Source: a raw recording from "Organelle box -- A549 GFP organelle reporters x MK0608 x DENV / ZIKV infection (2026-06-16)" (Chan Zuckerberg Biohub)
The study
Live human A549 lung adenocarcinoma cells carrying one GFP organelle marker and one mCherry virus reporter are filmed with or without dengue or Zika virus, in MK-0608 (an inhibitor of viral genome replication) or its solvent DMSO. The collection records organelles and infection reporters across these conditions.

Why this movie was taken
It is one of 8 fields of uninfected cells in 30 µM MK-0608, a no-virus comparison for the Zika wells; it was not chosen for any event. Top left: GFP-TOMM20, mitochondrial outer membrane (maximum projection, perhaps not the cells' whole depth). Top right: label-free phase, one plane. Bottom left: mCherry pAL17, Zika translocation sensor; from general knowledge, such sensors sit in the endoplasmic reticulum and move to the nucleus when cut by the viral protease. Bottom right: merge, GFP green, mCherry magenta. Spinning disk, 0.353 µm per pixel, 4 frames at 0, 6, 12 and 18 h after the first frame; cells can move, divide or detach unseen between frames. Gamma 0.7, fixed contrast, bright parts may saturate; no bleaching, drift or focus correction. Fields may overlap.

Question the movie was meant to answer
In uninfected, drug-treated cells, what do the mitochondria, the sensor's distribution and the cell population look like over 18 h, and does anything change?

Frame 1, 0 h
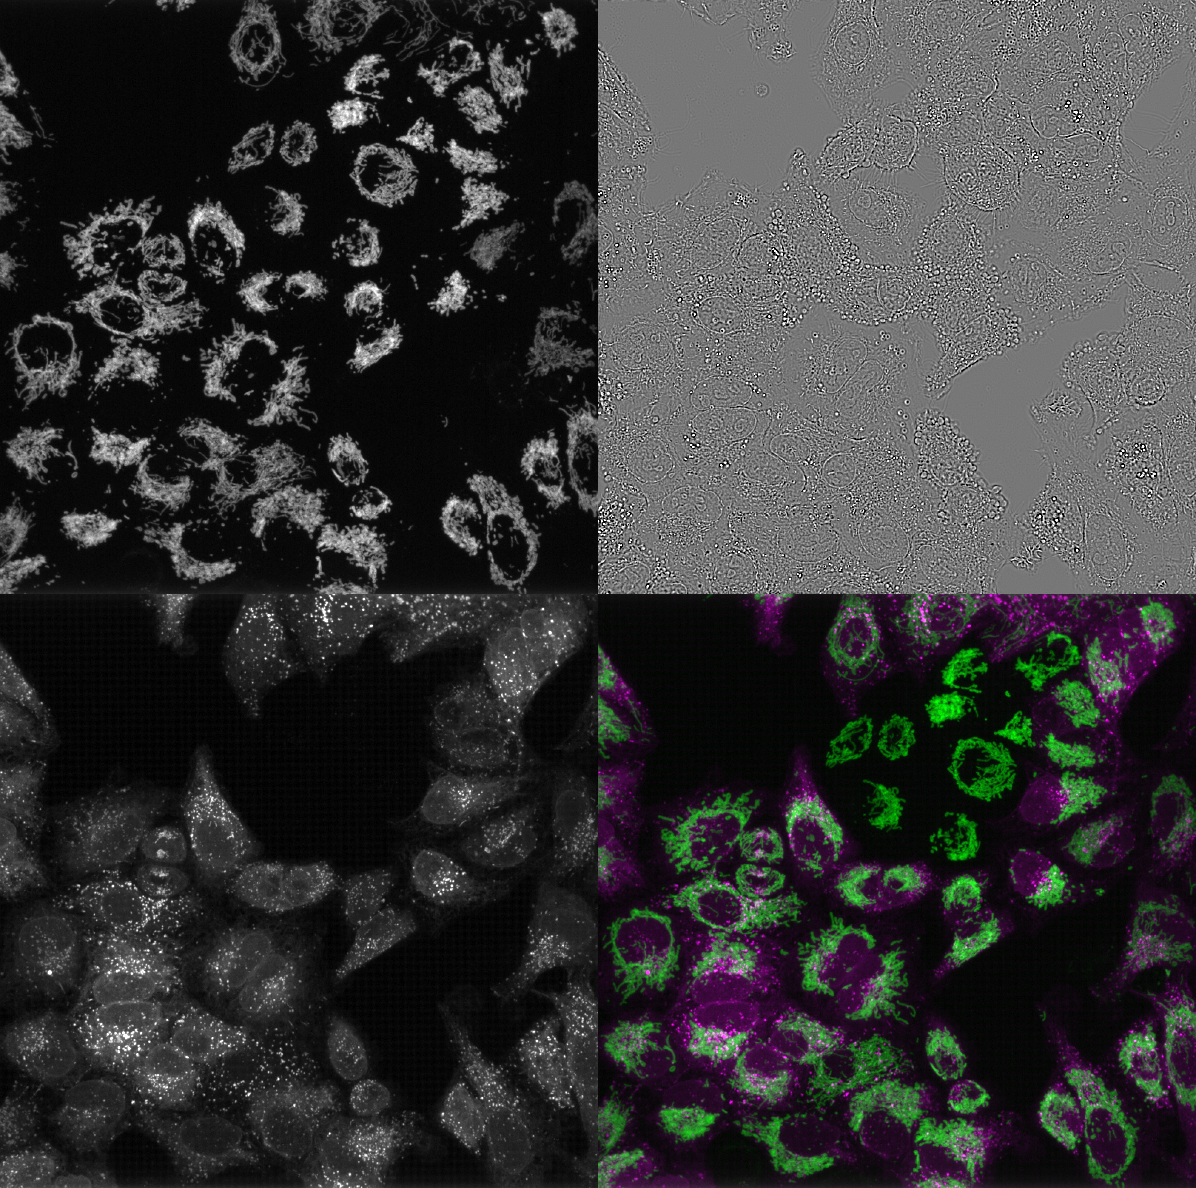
These A549 cells are uninfected lung carcinoma cells with two readouts. GFP-TOMM20 marks the outer membrane of mitochondria, which normally fuse, divide and move along microtubules. The pAL17 sensor should stay tethered to the endoplasmic reticulum unless Zika protease cuts it and its mCherry fragment enters the nucleus. MK-0608 is a nucleoside analogue aimed at the viral RNA polymerase. Some related 2'-C-methyl nucleosides are also used by mitochondrial RNA polymerase, so this well tests whether drug alone disturbs mitochondria, sensor or growth.

At the first frame the cells look viable. They spread in a patchy layer with open substrate, and most hold tubular mitochondria around or to one side of the nucleus, with shorter pieces in some cells. Two small, rounded neighbours with facing, mirror-like mitochondria are probably newly divided daughters. Sensor level varies: a cluster beside the large gap has mitochondria but almost no mCherry, so those cells cannot report. Elsewhere mCherry is diffuse with many bright cytoplasmic puncta, possibly sensor aggregates or lysosomal mCherry. Some nuclei carry signal comparable to their cytoplasm; without virus, this is baseline rather than viral cleavage. Phase shows abundant round granules or vesicles in and along many cells, whose identity and link to the drug cannot be judged here.

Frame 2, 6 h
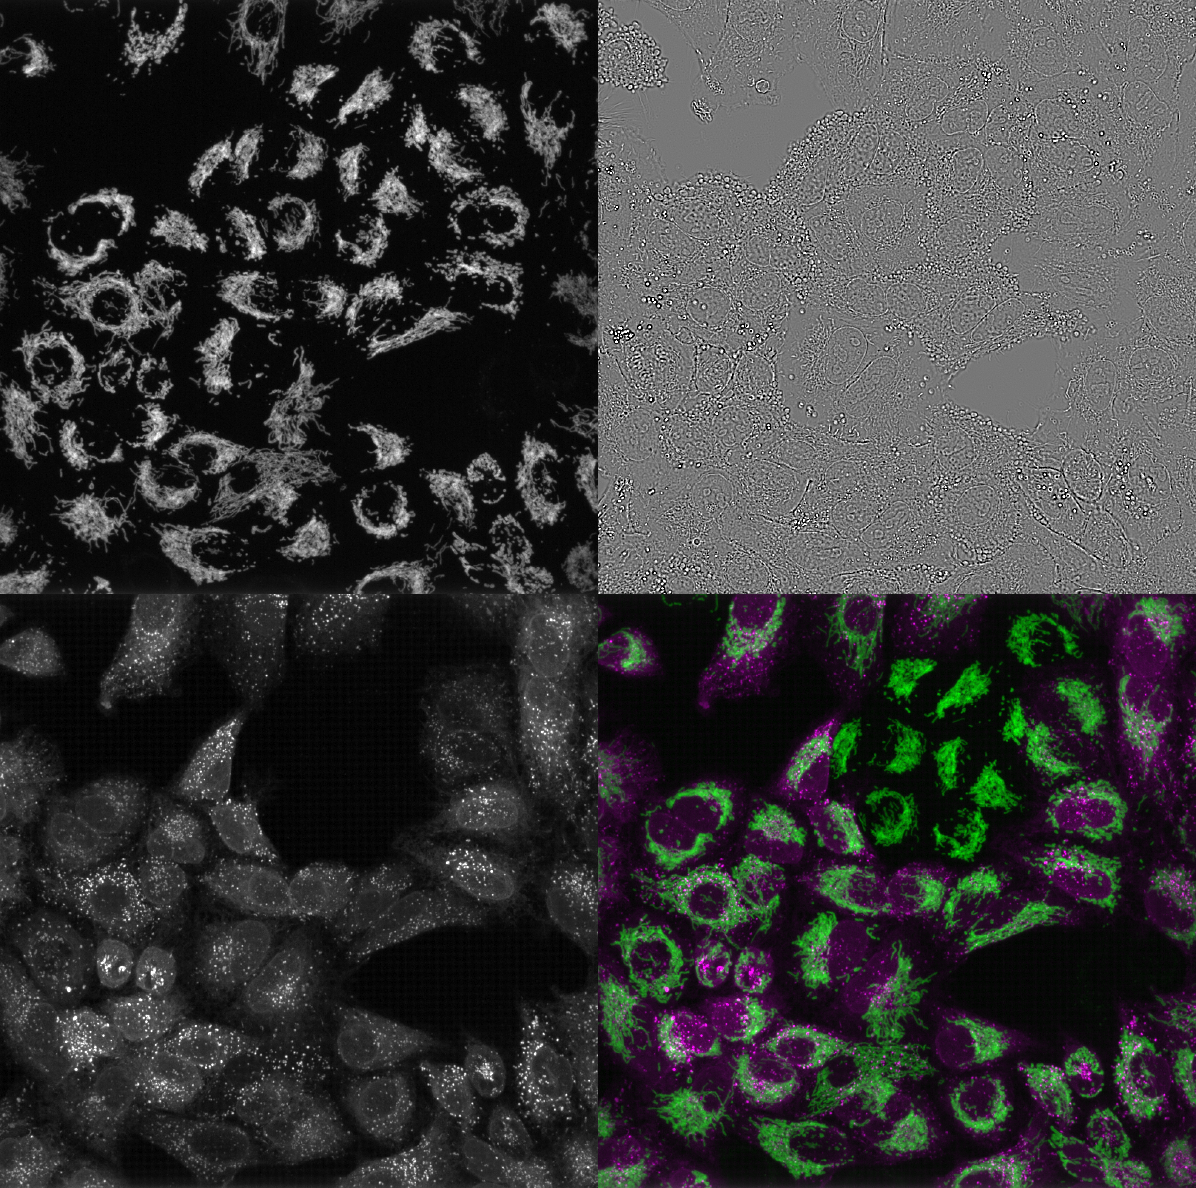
The population is still moving and probably dividing in drug. Cells have rearranged over six hours, and those bordering the two main gaps now extend over some of the substrate that was bare. A new pair of small, compact neighbours with bright sensor clumps is probably recently divided daughters, though I did not see mitosis. The earlier pair is no longer recognisable; its cells may have respread, but I cannot track them.

Mitochondria remain tubular, with no general shift to fragments or swollen spheres. Long, roughly parallel tubules run through an elongated cell at the gap edge, as expected if they align with microtubules along its axis. This argues against severe early disruption of mitochondrial shape, but does not test respiration or mitochondrial transcription.

The sensor shows no population-wide move into nuclei, and its puncta persist. Its brightness in small cells probably partly reflects their rounding and thickness. The sensor-negative cluster remains negative, consistent with a stable non-expressing subpopulation.

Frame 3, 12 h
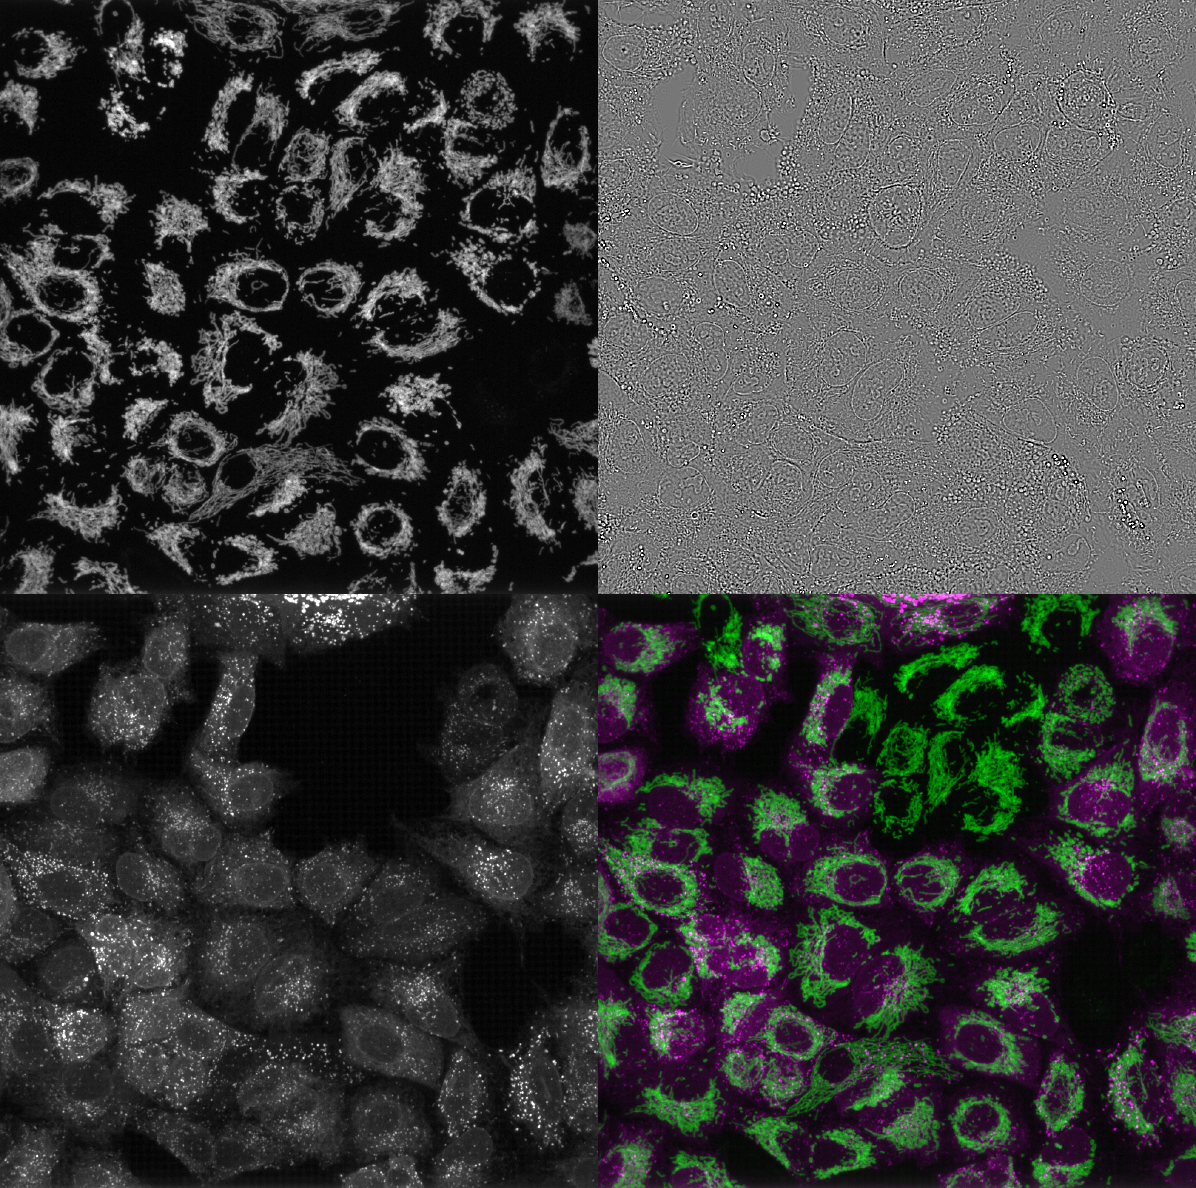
The cells have nearly closed the layer, and some of them appear to be entering division. By 12 h bare substrate is about 1% of the field, against about 11% at the start: the right-hand gap is largely covered, and only pockets surround a cell in the upper gap. Migration, spreading and division could all contribute. Two large cells have rounded up, one inside the sensor-negative cluster and one dimly sensor-positive at its border. Both hold short, scattered mitochondria around a central clear zone, and in the sensor-positive cell that zone also excludes sensor and lacks the rim seen around interphase nuclei. This fits mitosis, when mitochondria normally fragment (PMC3542011), though no chromosome marker confirms it. Drug has therefore not visibly stopped population expansion.

Elsewhere most mitochondria remain tubular. The elongated cell that bordered the closing gap at 6 h no longer shows its straight bundle; mitochondria there now curve around nuclei, probably reflecting changed cell shape. A different cell, inside the layer, holds a long parallel array. A few cells, including the one in the upper gap, hold shorter or clumped mitochondria, too few to indicate a general drug response.

The sensor still shows no population-wide nuclear shift. A cell at the upper edge carries exceptionally bright cytoplasmic puncta; it may have moved in or accumulated sensor. The mCherry-negative cluster persists, and phase reveals cells beside the closing gap with almost neither marker, so fluorescence alone underestimates coverage.

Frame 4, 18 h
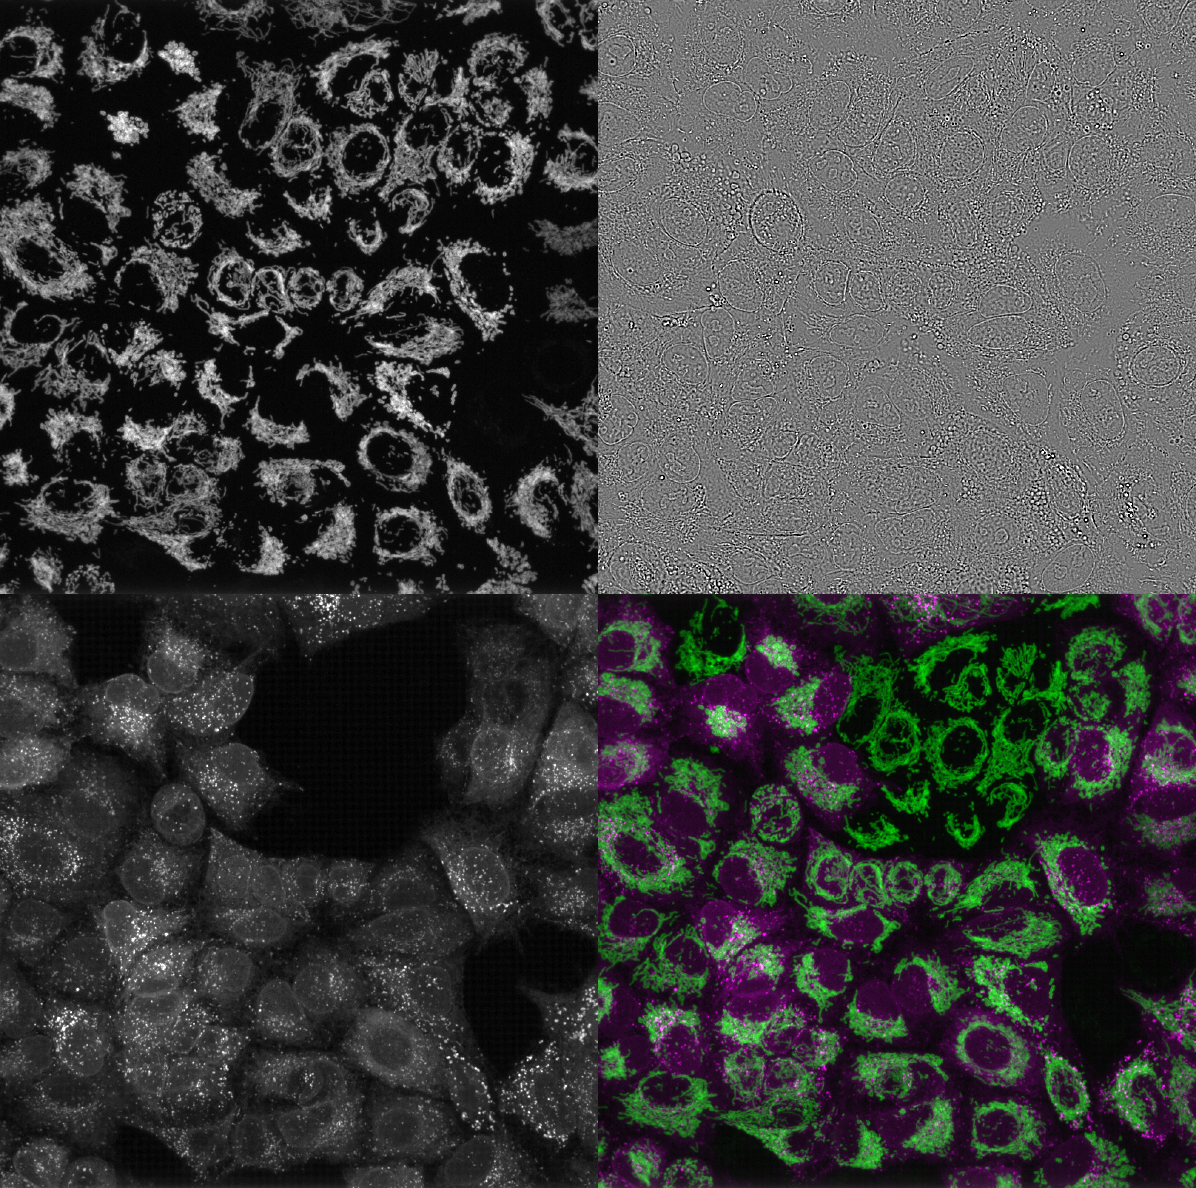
The cells are still multiplying in drug at 18 h. Where two neighbours with mitochondrial rings sat below the sensor-negative cluster at 12 h, four small cells now stand in a row, each with curled tubules; most likely both divided, unseen between frames. The two rounded cells of 12 h are gone, and small neighbours stand near where each was, with tubular or short mitochondria; they are probably the daughters, though none was followed. Another cell has rounded up, with short, scattered mitochondria around a central zone that excludes sensor. This again fits mitosis, although no chromosome marker confirms it. Small, closely packed cells in the sensor-negative cluster suggest that lineage is proliferating too.

The layer is now essentially closed. Sensor-positive cells and at least one without sensor have filled the upper gap. The areas on the right that look empty in fluorescence are occupied: phase shows spread cells with intact nuclei and nucleoli that carry almost neither marker. The long parallel mitochondrial array is no longer recognisable, so its cell probably moved or reshaped.

Tubular mitochondria still dominate; only scattered cells show short or clumped ones. The sensor remains punctate and diffuse without a population-wide nuclear shift, and the very bright upper-edge signal is reduced, perhaps by movement out of view. Over 18 h I see no general drug toxicity, but this field alone cannot exclude slower growth or subtler effects.

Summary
Uninfected A549 cells divide and migrate, and their mitochondria change arrangement with cell shape. The pAL17 sensor should stay on the endoplasmic reticulum because no Zika protease is present to cut it. MK-0608 targets the viral polymerase, so any change here would reflect the drug itself or culture conditions.

At 0 h the cells form a patchy layer with mostly tubular, perinuclear mitochondria. By 6 h they have rearranged and spread over bare substrate, and a compact pair suggests recent division. By 12 h they nearly close the layer. Two rounded cells, one in the sensor-negative cluster and one at its border, hold short, scattered mitochondria and may be in mitosis. By 18 h the layer is essentially closed, partly by cells with almost neither marker. A row of four small cells stands where two were, small neighbours stand near where the rounded cells were, and another cell has rounded. Each fits proliferation, though no chromosomes or complete divisions were seen. Tubular mitochondria dominate throughout, and the sensor stays diffuse and punctate with no collective shift into nuclei.

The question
The movie answers most of it. Mitochondria stay mostly tubular, with no trend in fragment length. The sensor keeps its mixed pattern: nuclear signal is about 0.8 of the surrounding cytoplasm in a typical sampled cell at every time, and a minority of nuclei match or exceed their cytoplasm without virus. In a Zika-infected DMSO field the same ratio is about 4 at 18 h, so this is a usable background for scoring infection. The population does change: bare substrate falls from about 11% of the field to 5% at 6 h, about 1% at 12 h and almost none at 18 h, with probable divisions throughout. One uninfected DMSO field closes comparably (about 14% to 2%), with a similar rise of about 1.5-fold in mitochondria-covered area and similar fragment lengths. This argues against a large drug effect, but single fields cannot exclude modest slowing, and shape does not report respiration. Six-hour gaps also hide cell loss, arrivals and individual histories.

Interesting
1. A compact group lacks sensor but keeps TOMM20. It persists at all times and seems to gain cells (roughly eight or nine at 0 h, about eleven or twelve at 18 h). It may be a clone that silenced or never received pAL17. I am confident it persists, moderately that it is a clone. Sort these cells and measure reporter DNA and transcript; film every 10 minutes to trace lineage.

2. Sensor puncta vary greatly between cells without virus, and also in the DMSO field, so they do not need the drug. They could be aggregates, or lysosomes, where mCherry fluorescence persists (PMC3931630). The variation is clear; its cause is a guess. Co-stain for LAMP1 and an endoplasmic reticulum marker, and block lysosomal acidification.

3. Round granules, conspicuous along many cell edges at 0 and 6 h, look less prominent at 18 h. They could be vesicles, blebs or lipid droplets that diminish as cells crowd and free edges disappear. Granular cells also occur in the DMSO field, so the drug is not required. Confidence in the decline is low because phase is one plane without focus correction. Stain for lipid and plasma membrane, take phase stacks, and compare densities with replicate DMSO fields.

